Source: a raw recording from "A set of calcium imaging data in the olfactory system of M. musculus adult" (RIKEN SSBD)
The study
Two-photon GCaMP imaging of living adult mice at several levels of the olfactory system (sensory neuron cell bodies, their axon terminals in glomeruli, mitral/tufted cells), comparing activity during nasal airflow and during odors at several dilutions.

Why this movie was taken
It is one of many recordings in that collection, a full-field one made with benzaldehyde 1:100 (dilution inferred from the file name). The mouse is tracheotomized, with artificial sniffing, one cycle per 0.6 s (inferred). GCaMP3 reports calcium in mitral/tufted cells of the olfactory bulb (dendrites in glomeruli, inferred). Both panels show the same 509 x 509 µm field, 1.99 µm per pixel. Left: gray fluorescence, fixed contrast. Right: dF/F against the mean of 48-53 s, with 4 µm blur: black no change, red +30%, yellow +80%, white +150% or more, blue -25%, cyan -50%. There are 88 frames, 0.429 s apart, as a 3-frame running mean, from 39.9 to 77.3 s of an 81 s recording. Stimulus times are not recorded; onset at about 55 s is only inferred, from sampled trials of the series, and the end is unknown. Detector offset, motion and bleaching are uncorrected. Single sniffs cannot be resolved; fast flicker or banding may be aliasing.

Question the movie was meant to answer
Does mitral/tufted calcium change around the time of the odor, and if so where, in which direction and for how long?

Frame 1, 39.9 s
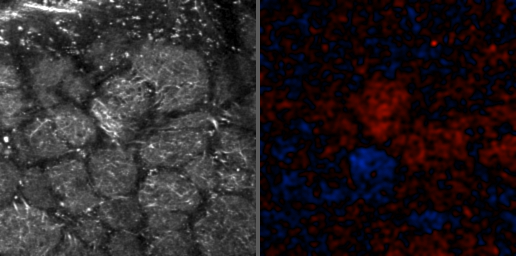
These are olfactory bulb glomeruli, rounded knots of neuropil, many roughly 80-120 µm across, where the apical dendrites of mitral and tufted cells branch and receive their input. GCaMP3 in those dendrites picks out fine branching tufts inside each glomerulus, separated by darker borders where periglomerular cell bodies probably lie. From other work, each glomerulus collects axons of sensory neurons that express one odorant receptor, so an odor should engage a particular subset. Local interneurons can also inhibit mitral/tufted cells, so calcium may fall as well as rise. Airflow alone can drive this circuit, because sensory neurons respond to mechanical stimulation; here artificial sniffing keeps that drive regular, and benzaldehyde will be added to it.

The frame falls well before the inferred odor onset, and the network is in its airflow-driven resting state, which is not uniform. Of two central glomeruli, one above the other, the lower sits about 6% below its own 48-53 s level, with the deficit following its outline, while the upper sits about 11% above and a more diffuse zone beside it is also raised. Sniff-locked activity caught at different phases in different glomeruli could produce this, as could uneven airflow input or inhibition; this first frame also averages fewer scans than later ones, so it shows such swings more strongly. Any odor response must exceed them.

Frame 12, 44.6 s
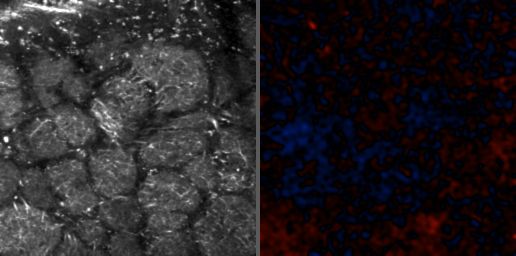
The bulb remains in its airflow-driven resting state, and the fluctuations do not build into a lasting response. Mitral/tufted dendrites in the lower of the two central glomeruli lose their calcium deficit within about a second, dip weakly again near 41.6 s, then return close to their 48-53 s level, while the raised upper one subsides to within a few percent of reference. A small glomerulus near the lower edge goes from about 7% below its reference level to as much above it. The larger oval glomerulus touching it rises briefly by about 8% around 43.8 s and falls back within a second.

Slower offsets appear too: from about 42.5 s a glomerular pair on the left stays mostly low, by 5-8% in its outer member, while the large lower-left glomerulus stays mildly high. That neighbours differ in sign and timing supports partly independent activity in each unit, and argues against a shared change in drive. Uneven sensory input or periglomerular inhibition could probably produce this; at this scan rate 0.6 s sniffs would appear as swings of about 1.5 s, which may explain the brief changes but not the slower ones.

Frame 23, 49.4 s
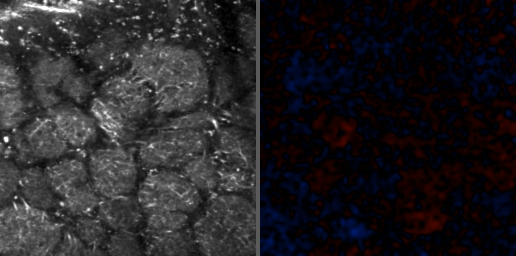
The bulb is still in its airflow-driven state, and no glomerulus shows a lasting response. The slower offsets noted earlier do not hold: mitral/tufted dendrites in the left-hand pair stay low until about 46.8 s, then recover, and the inner member is slightly above reference by 49.4 s, while the large lower-left glomerulus loses its surplus and dips. Since the reference window starts at 48 s, some of this convergence is expected.

Around 46.3-46.8 s, calcium rises by about 7% in the larger oval glomerulus near the lower edge while the small one beneath it falls about 5% below reference. By 47.6 s the larger rise has gone, and by 49.4 s the small one is up again. Such opposite, outline-following swings fit separately driven units, possibly with inhibition between neighbours. However, the 46.8 s pattern also spans a band of rows, so sniff aliasing with different phases per glomerulus is equally plausible and weakens the case for independent activity.

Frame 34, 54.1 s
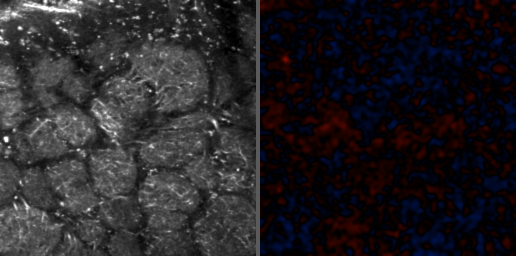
The bulb is still in its airflow-driven state just before the inferred odor onset, and mitral/tufted calcium shows no lasting rise or fall. The upper of the two central glomeruli, called simply the central glomerulus from here, dips by about 4% with its large upper neighbour at 51.1 s. By 53.2 s it is raised by a similar amount, along with the central unit just below it, and within another second both have lost most of that gain. The small glomerulus beneath the larger lower oval, raised at 49.4 s, falls about 7% below reference by 52.4 s and then recovers.

Neighbours can therefore move together as well as oppositely, which hints at some shared drive, probably sniff-locked input, on top of local differences; but these swings are hardly larger than the resting scatter, and aliased sniffs could produce both patterns. At 54.1 s a weak rise of about 5% touches the inner member of the left-hand pair, no larger than earlier swings, so it cannot be called an odor response.

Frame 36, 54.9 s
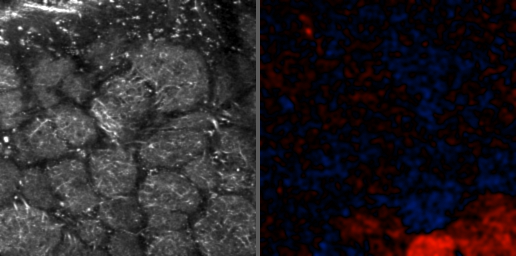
Mitral/tufted dendrites now make the first rise that clearly exceeds the resting swings, and its timing fits the inferred odor onset. At 54.5 s the lower glomeruli show only weak fluctuation. By 54.9 s calcium, averaged over each glomerulus, is up by about 25% in one at the lower edge and 10-12% in the large lower-right glomerulus beside it, with a faint rise around a small oval glomerulus to their left. The rise is selective: the lower-left glomerulus, imaged in the same rows, stays at reference, as expected if benzaldehyde engages only some receptor types or reaches them at different times.

Between the rising units, the small glomerulus above the lower-edge leader and the lower part of the larger oval above that dip by about 4%, with a sharp boundary against their active neighbours. Interglomerular inhibition could cause this, and a second benzaldehyde trial of this field shows a similar weak dip, but it had begun faintly by 54.5 s and is no larger than resting swings. Lower rows are probably scanned last, so they could show the onset first; higher glomeruli may still respond. Frame averaging also blurs the exact start.

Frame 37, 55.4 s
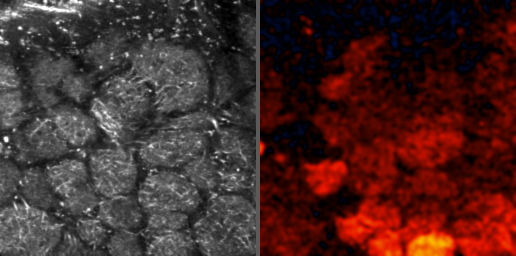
Mitral/tufted dendrites now respond across most of the glomerular field, but with very unequal strength, as expected if benzaldehyde strongly drives some receptor-defined inputs and weakly drives others. The lower-edge glomerulus that led the rise has climbed to about +55%, its large lower-right neighbour to about +25%, and the small oval glomerulus and those beside it have joined at about +25-35%. New rises of about +20-25% appear in the oval glomerulus right of centre and a left-of-centre unit, with weaker ones in a small upper-left glomerulus and the upper-right corner. Below the left-of-centre unit the signal stops sharply at a part that stays at reference and probably belongs to a separate glomerulus. In the left-hand pair only the inner member rises, by about 10-20%.

The territory that dipped at 54.9 s is now mildly raised, so the dip was brief and gives little support to sustained interglomerular inhibition. Upper glomeruli joining one frame later fits scan order and does not establish a spreading wave. The weak rise across borders may include out-of-focus neuropil.

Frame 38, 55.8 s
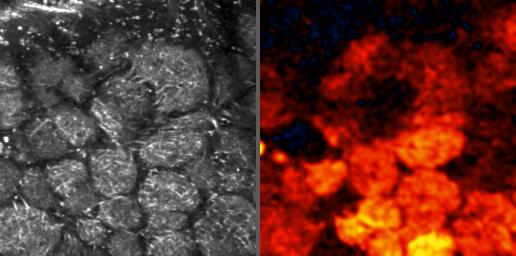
Odor-driven excitation is now strengthening within separate glomeruli, so the response map sharpens. Mitral/tufted calcium in the oval glomerulus right of centre climbs from about +19% to +45%, the two large units beside and below it rise to roughly +32-37%, the inner member of the left-hand pair reaches about +20-40%, and the lower-edge leader is near +75%. The sharp outlines, with a small unit beside this group barely raised, make out-of-focus neuropil or movement poor explanations. Summed sensory input over successive sniffs and slow GCaMP3 kinetics probably both shape the climb, which frame averaging also stretches.

Two glomeruli do not join. The central one loses its slight rise and returns to about reference, and the outer member of the left-hand pair stays flat or slightly low as its partner brightens. Inhibition recruited by active neighbours could do this; a second trial repeats the central dip but not the outer member's failure to respond.

The lower-left glomerulus, which I took as unresponsive at 54.9 s, is now up roughly 25%, so it was late or weak.

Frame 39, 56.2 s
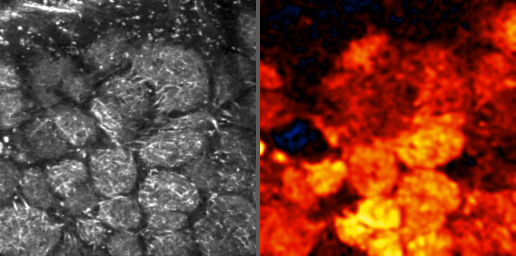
Odor-driven excitation now recruits the upper field: mitral/tufted calcium rises to about +16-18% in the central glomerulus, +28% in its large upper neighbour, +43% in the small upper-left glomerulus and over +50% at the upper-right corner, while the oval glomerulus right of centre reaches about +55%. The central unit's return to reference at 55.8 s was therefore brief, which weakens my suggestion that active neighbours were inhibiting it; a weak or slower input fits better.

The core of the outer member of the left-hand pair instead sits about 5% below reference while nearly everything around it rises. Lateral inhibition or loss of airflow-driven input could hold it down, but the deficit is no larger than its resting swings, and in a second trial the same glomerulus rises by about 15%, so no fixed suppression is shown.

The lower-edge leader turns down from about +75% to +60% as the glomeruli to its left climb to about +75-80%. Glomeruli thus differ in time course as well as strength. Early adaptation or feedback inhibition could explain the turn; frame averaging hides its exact moment.

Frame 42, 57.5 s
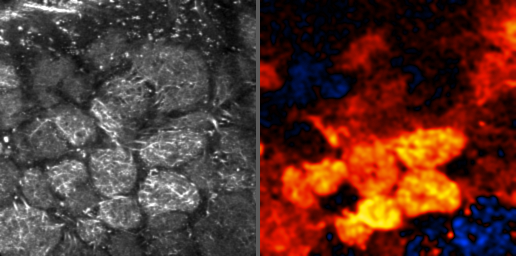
Benzaldehyde responses are now splitting into sustained and brief types, so the active map narrows although the odor drive appears to continue. Mitral/tufted calcium holds near +55% in the oval glomerulus right of centre and the left-of-centre unit, near +78% in the small oval near the lower edge, and reaches about +58% in the large unit below the right-hand oval. Meanwhile the lower-edge leader falls from about +60% and the small glomerulus above it from about +48%, both to reference. The large lower-right glomerulus falls from about +30% to 6% below reference, and the large upper neighbour of the central glomerulus loses its rise.

Active units persisting beside these argue against odor offset or a shared imaging change, and a second trial shows the same split, so it belongs to this odor and these glomeruli rather than to sniff aliasing. Falling below the airflow-driven level suggests that recruited periglomerular or other interneurons suppress these dendrites, or that their sensory input drops; adaptation could contribute.

A dim upper-left territory also sinks, but only by about 4%, whereas the outer member of the left-hand pair returns to reference.

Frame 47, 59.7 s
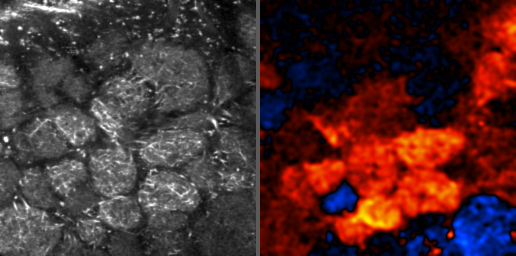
Mitral/tufted dendrites enter a slower phase: excitation fades gradually while suppression deepens in particular glomeruli. Calcium slides from about +55% to +40% in the oval glomerulus right of centre and from +58% to +37% in the large unit below it, while the left-of-centre unit falls to about +35%. Sensory adaptation, feedback inhibition or declining odor could each explain this; with the odor's end unknown, the movie cannot separate them, although in anesthetized mice adaptation of glomerular responses to a 30 s odor was traced mainly to the sensory periphery [PMC4585128]. The steady course makes aliased sniffs unlikely, apart from a small ripple of about 1.5 s on the active units.

The small unit beneath the left-of-centre one sinks steadily from reference to about -17%, which supports my view that it is a separate glomerulus. Suppression in the large lower-right glomerulus also deepens to about -14% and fills its outline. Because both drop while their neighbours remain active, sustained interneuron inhibition is plausible. Loss of excitatory input is at least as likely: in paired imaging elsewhere, suppressed mitral/tufted calcium was nearly always accompanied by a fall in glutamate [PMC8059884].

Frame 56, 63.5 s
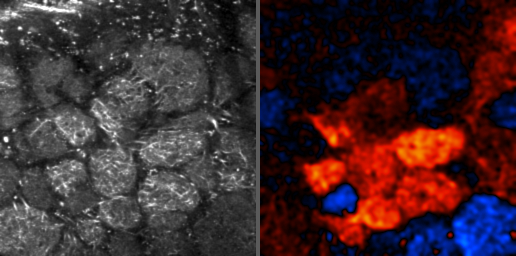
Excitation in mitral/tufted dendrites is now settling into a plateau in a few glomeruli and draining from weaker ones. Calcium holds near +40% in the oval glomerulus right of centre, +35% in the left-of-centre unit and +50% at the edge of the inner member of the left-hand pair, so the gradual fading I described at 59.7 s is not general. GCaMP3 signals usually decay within about a second once activity stops, so these plateaus probably need continued input, whether lingering odor or persistent firing. The small oval glomerulus near the lower edge instead slides from about +57% to +38%, the large unit below the right-hand oval from +37% to +25%, and the small unit left of the left-of-centre one loses its rise by about 62 s, suggesting unequal adaptation or inhibition. The outer member of the left-hand pair rises weakly, to about +10% at 60-61 s, and returns.

Suppression persists and widens: the lower-edge leader deepens to about -12%, the large upper neighbour dips by about 4%, and a right-edge unit slips to about -5 to -8%. The unit beneath the left-of-centre one deepens to about -20% beside a steady neighbour, so fading stray light explains little of it. Inhibition or lost input remain possible; bleaching could add to the weak upper dip.

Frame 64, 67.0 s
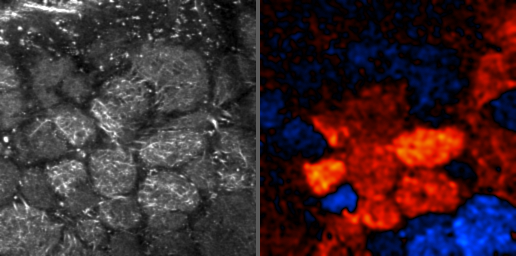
The mitral/tufted network largely holds its split state, about 12 s after the inferred onset. Calcium stays near +40% in the oval glomerulus right of centre and in the left-of-centre unit. The lower-right glomerulus and the unit beneath the left-of-centre one remain about 17-20% below reference, the lower-edge leader about 15%. GCaMP3 decay alone cannot hold such levels, so continuing input and continuing suppression, or lost input, are likely.

Intermediate responders fade: the small oval glomerulus near the lower edge slips to about +28%, while the large unit below the right-hand oval stays near +20%, with only the small ripple expected from aliased sniffs.

At 67.0 s a unit at the lower edge, between the large lower-left glomerulus and the small oval one, begins to rise, to about +13%. It had been at reference since about 57 s, so this is a new recruitment, just detectable in the rows probably scanned last.

The outer member of the left-hand pair is again slightly below reference by 67.0 s, by about 5%, and a small unit beside the two active right-hand glomeruli sits near reference. Neither deficit exceeds resting swings, so neither adds evidence for local inhibition.

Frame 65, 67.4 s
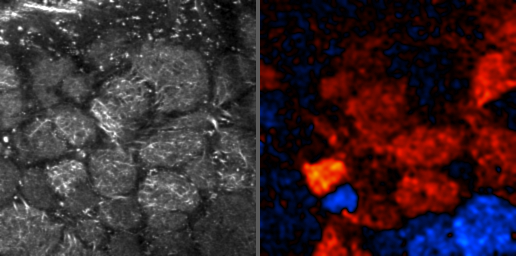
The odor-evoked map changes abruptly, as mitral/tufted dendrites in several excited glomeruli lose calcium together. The oval glomerulus right of centre falls from about +39% to +17%, the small oval one near the lower edge from +28% to about +11%, the inner edge of the left-hand pair from +43% to +24%, and the glomerulus between the small oval and the central one returns nearly to reference. The left-of-centre unit stays near +40% and the large unit below the right-hand oval falls only slightly, so a shared imaging change is unlikely.

Other units gain calcium at the same moment. The lower-edge unit between the lower-left and small oval glomeruli, silent during the plateau, climbs to about +24%; the small upper-left glomerulus goes from 6% below to 7% above reference; and the central and upper-right units rise a little. Odor ending, with excitation withdrawn in some units and offset responses or lifted inhibition in others, is the simplest explanation. A second trial changes in the same way at the same moment, so the switch is locked to the stimulus and not to chance sniff phase. Strong suppression nevertheless persists at lower right and beneath the left-of-centre unit.

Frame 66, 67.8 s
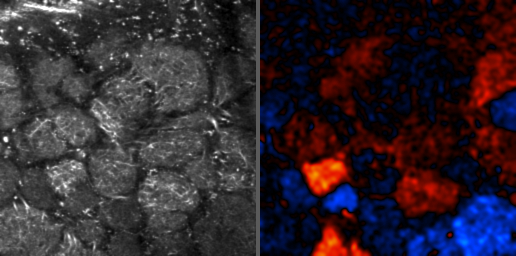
Mitral/tufted dendrites in the failing glomeruli keep losing calcium while other units switch on, so the odor map is being replaced rather than simply fading. The oval glomerulus right of centre drops from about +17% to +6%, the central one loses its brief rise, and the small oval one near the lower edge dips slightly below reference. A second falling frame favours a real loss of drive over flicker, but the three-frame average would also spread one sudden drop this way.

The lower-edge unit beside the large lower-left glomerulus strengthens to about +36%. Because it stayed near reference through most of the excited period, this is an offset response, not persistence or lingering odor; release from inhibition is one plausible cause. Weaker rises of similar timing reach about 12% in the small upper-left glomerulus and 7% in the outer member of the left-hand pair. The left-of-centre unit, by contrast, was excited from the start and holds near +38%, through persistent activity or lingering input.

The right-edge unit falls to about -10%, and the unit left of the left-of-centre one dips by a similar amount. Suppression is therefore not lifting everywhere along with excitation; it is being redistributed.

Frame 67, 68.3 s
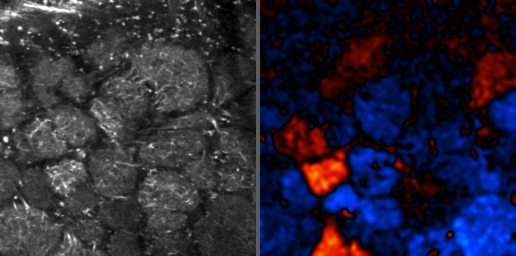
Mitral/tufted drive is now failing in the last strong right-hand responder, and calcium in much of the middle of the field drops below the airflow-driven level. The large unit below the right-hand oval falls from about +15% to near reference, so it lost its drive about half a second after its neighbours. The oval itself goes to about 5% below reference, the central glomerulus and the unit below it to about -10%, and the small oval to about -15%.

A third falling frame favours odor withdrawal, with lingering inhibition or adaptation depressing the airflow response; a sudden stop would be spread over three averaged frames in just this way. A sniff alias, expected to swing every 1.5 s or so, does not explain a one-way fall. Steady neighbours make bleaching or a focus shift unlikely: the left-of-centre and lower-edge units hold near +36%, the first continuing its odor response, the second at the crest of its offset response.

The outer member of the left-hand pair also rises further, to about +13%, at the same time as the small upper-left glomerulus. Both rise at this point in a second trial too, so they are probably weak offset responses rather than resting swings; release from inhibition could explain them.

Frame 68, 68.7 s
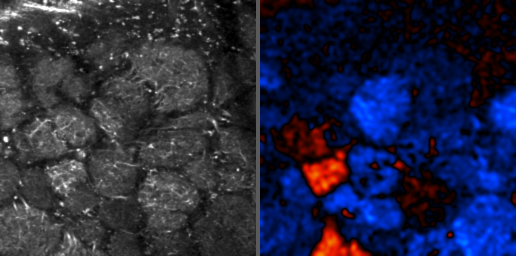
Calcium in mitral/tufted dendrites of the central glomerulus keeps falling, now to about -20% and filling its outline, while the large upper neighbour changes little and sits 5-7% below reference. The right-edge unit sinks in parallel to about -22 to -25%, and an upper glomerulus at the left edge drops to about -15%. None of these was strongly excited just before, so adaptation after strong excitation explains the fall poorly. Interneuron inhibition or weakened airflow-driven input fits better. The central fall has nearly the same size and timing in a second trial, so it follows the end of the main response rather than chance sniff phase.

The weak offset rises fade at the same time. The outer member of the left-hand pair halves to about +7%, and the small upper-left glomerulus and the upper-right unit return to reference, so these rises lasted only one to two seconds.

The large unit below the right-hand oval stops falling, near reference. The left-of-centre unit stays near +30% and the lower-edge offset responder near +35%, while suppression persists at lower right and beneath the left-of-centre unit, so the altered map is not simply returning to its pre-odor state.

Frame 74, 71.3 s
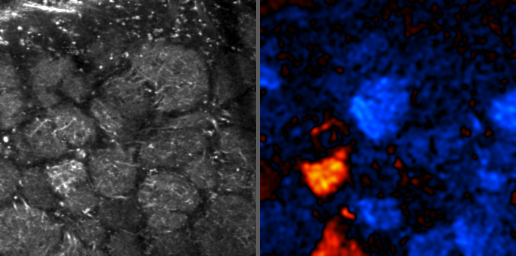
Mitral/tufted dendrites are settling into a slow phase in which most of the altered map relaxes while one glomerulus gains activity. The left-of-centre unit climbs gradually from about +33% to nearly +50%, which simple decay of an ended response would not produce. The lower-edge unit slips from about +29% to +25%, as a decaying offset response would, so the two do not share one lingering input. Persistent firing or release from inhibition in the left-of-centre unit is plausible, since suppression also lifts around it. The unit beneath it recovers from about -15% to -5%, as does the one to its left, and suppression weakens at lower right.

Recovery is not general: the central, right-edge and upper left-edge glomeruli stay 20-27% below reference and the small oval, a former strong responder, about 15% below, so inhibition or weak airflow drive persists there. The right-hand oval stays slightly low, and the large unit below it near reference, which supports a lasting loss of odor drive since 67.4 s. These held levels rule against sniff aliasing. The outer member of the left-hand pair also returns to reference, so its offset rise was brief.

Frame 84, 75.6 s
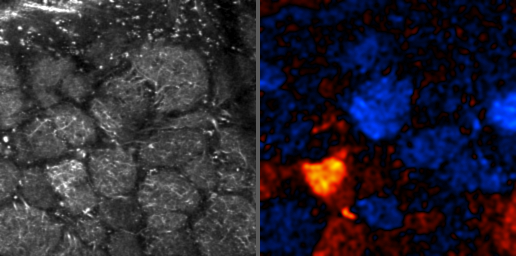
Suppression of mitral/tufted dendrites in the large lower-right glomerulus, held for more than ten seconds, now ends and reverses. Calcium there climbs from about -10% to near reference by 74.3 s, first on its outer side, which then steps to about +16% at 74.7 s and stays up while the inner part only reaches reference. Release from interneuron inhibition with rebound firing, or returning airflow-driven input, could produce this. A second trial recovers along the same course, which argues against sniff aliasing, and bleaching would act in the opposite direction. The small glomerulus above the lower-edge leader also rises, to about +5-10%, and the leader itself returns to reference.

Release is not general: the right-edge unit stays near -25%, the central glomerulus eases only from about -23% to -17%, and the small oval from about -15% to -8%. The right-hand oval, a former strong responder, stays about 10% low. Recovery therefore follows a separate course in each glomerulus rather than one shared reset.

The left-of-centre unit stops climbing and holds near +55%, while the lower-edge offset response decays to about +13%, which supports persistent local activity in the first over one lingering odor input. The unit beneath the left-of-centre one becomes slightly raised, though stray light may contribute.

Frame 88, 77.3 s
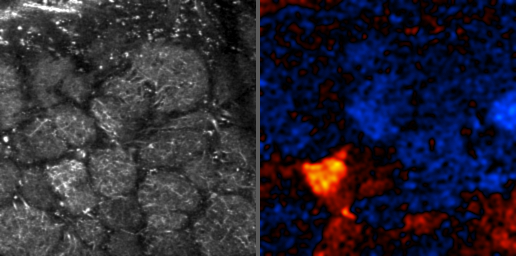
Suppression of mitral/tufted dendrites in the central glomerulus continues the gradual easing of the last few seconds: calcium stays near -16% until 76.9 s and is about -12% at 77.3 s. That final step may include a sniff-related swing, since the last frame is probably less smoothed. The right-edge glomerulus stays near -25%, so release again comes at different times. The small oval glomerulus near the lower edge has returned close to reference. Reduced interneuron inhibition or returning airflow drive could explain either recovery.

The large lower-right glomerulus peaks near +14% around 76.4-76.9 s, higher on its outer side, then slips, as does the small glomerulus above the lower-edge leader. A brief rebound or a sniff-related swing riding on the recovery could produce this peak. A weak deficit of about 5-8% spreads across the right-hand field; bleaching may contribute, but sideways movement is negligible.

The left-of-centre unit still holds near +50%, some 22 s after the inferred onset, while the lower-edge offset response has decayed to about +11%. Excitation and suppression thus outlast the main response in selected glomeruli, although the unknown odor end leaves lingering stimulation and persistent activity unresolved.

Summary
Mitral and tufted cells send dendrites into glomeruli, where they meet sensory input of mostly one receptor type and local inhibition; GCaMP3 reports the resulting calcium. Until about 54 s, airflow drove only small, changing fluctuations of a few percent. From 54.9-56.2 s calcium rose in most glomeruli, unequally, reaching about +75-80% in several near the lower edge. By 57.5 s the map had split: several glomeruli stayed at +50% or more, whereas the lower-edge leader returned to reference and the large lower-right unit fell below it. Excitation and suppression then coexisted for about ten seconds. Between 67.0 and 68.3 s most excited units lost their signal together, while a lower-edge unit that had been silent since about 57 s rose to about +36%, an offset response, and the central, right-edge and upper left-edge glomeruli sank 15-25% below reference. The lower-right unit rose above reference from about 74.7 s, and the left-of-centre unit remained near +50% at 77.3 s.

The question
Yes: mitral/tufted calcium changes around the odor, in both directions and glomerulus by glomerulus. The rise is widespread at 55.4 s; by 59.7 s strong excitation in the central and right-hand field sits beside suppression at lower right and beneath the left-of-centre unit. By 68.3 s most of that excitation has gone, giving a main response of about 12-13 s, although brief responders lasted only 1-2 s. A second benzaldehyde trial in the same field gives nearly the same map with the same rise and fall times, so the pattern is locked to the stimulus, and the change at 67.0-67.4 s most likely marks odor offset. A few units differ between trials, notably the outer member of the left-hand pair and the right-edge unit, which was strongly excited in the other trial. At 77.3 s the left-of-centre unit is still high and the right-edge unit low, so their full duration is unknown. Without valve times or a blank trial, neither the exact odor period nor an effect of a switch in airflow can be settled. Sniff aliasing, expected at about 1.5 s, limits claims about small swings but not these sustained changes.

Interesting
1. Odor offset probably recruits its own glomeruli. The lower-edge unit stayed near reference through most of the odor period and rose only when the others fell, in both trials, with weaker rises in the small upper-left glomerulus and outer left-hand unit. Release from inhibition is one candidate; offset responses are known in bulb juxtaglomerular neurons [PMC3578271]. I am confident of the event, not the mechanism. Varying odor duration and imaging sensory terminals would test it.

2. The left-of-centre unit stayed excited for over 20 s and climbed again from about 70 s, as suppression beneath it lifted; the second trial repeats this. Persistent local firing or lingering odor could explain it. I am confident of the duration, less so of a link between neighbours. Measuring odor concentration, imaging sensory terminals and silencing periglomerular cells locally would test these.

3. Suppression came in two waves: lower right and beneath the left-of-centre unit during the odor, the central and edge glomeruli after about 68 s. Separate inhibitory circuits could produce this, but in other work suppressed mitral/tufted calcium nearly always accompanied reduced glutamate [PMC8059884], so lost sensory drive is at least as likely. The lower-right unit's excitation, suppression and later rise could likewise be inhibition with rebound or input falling and returning. Imaging terminals or glutamate together with calcium, with GABA receptor blockers and altered airflow, would separate these.

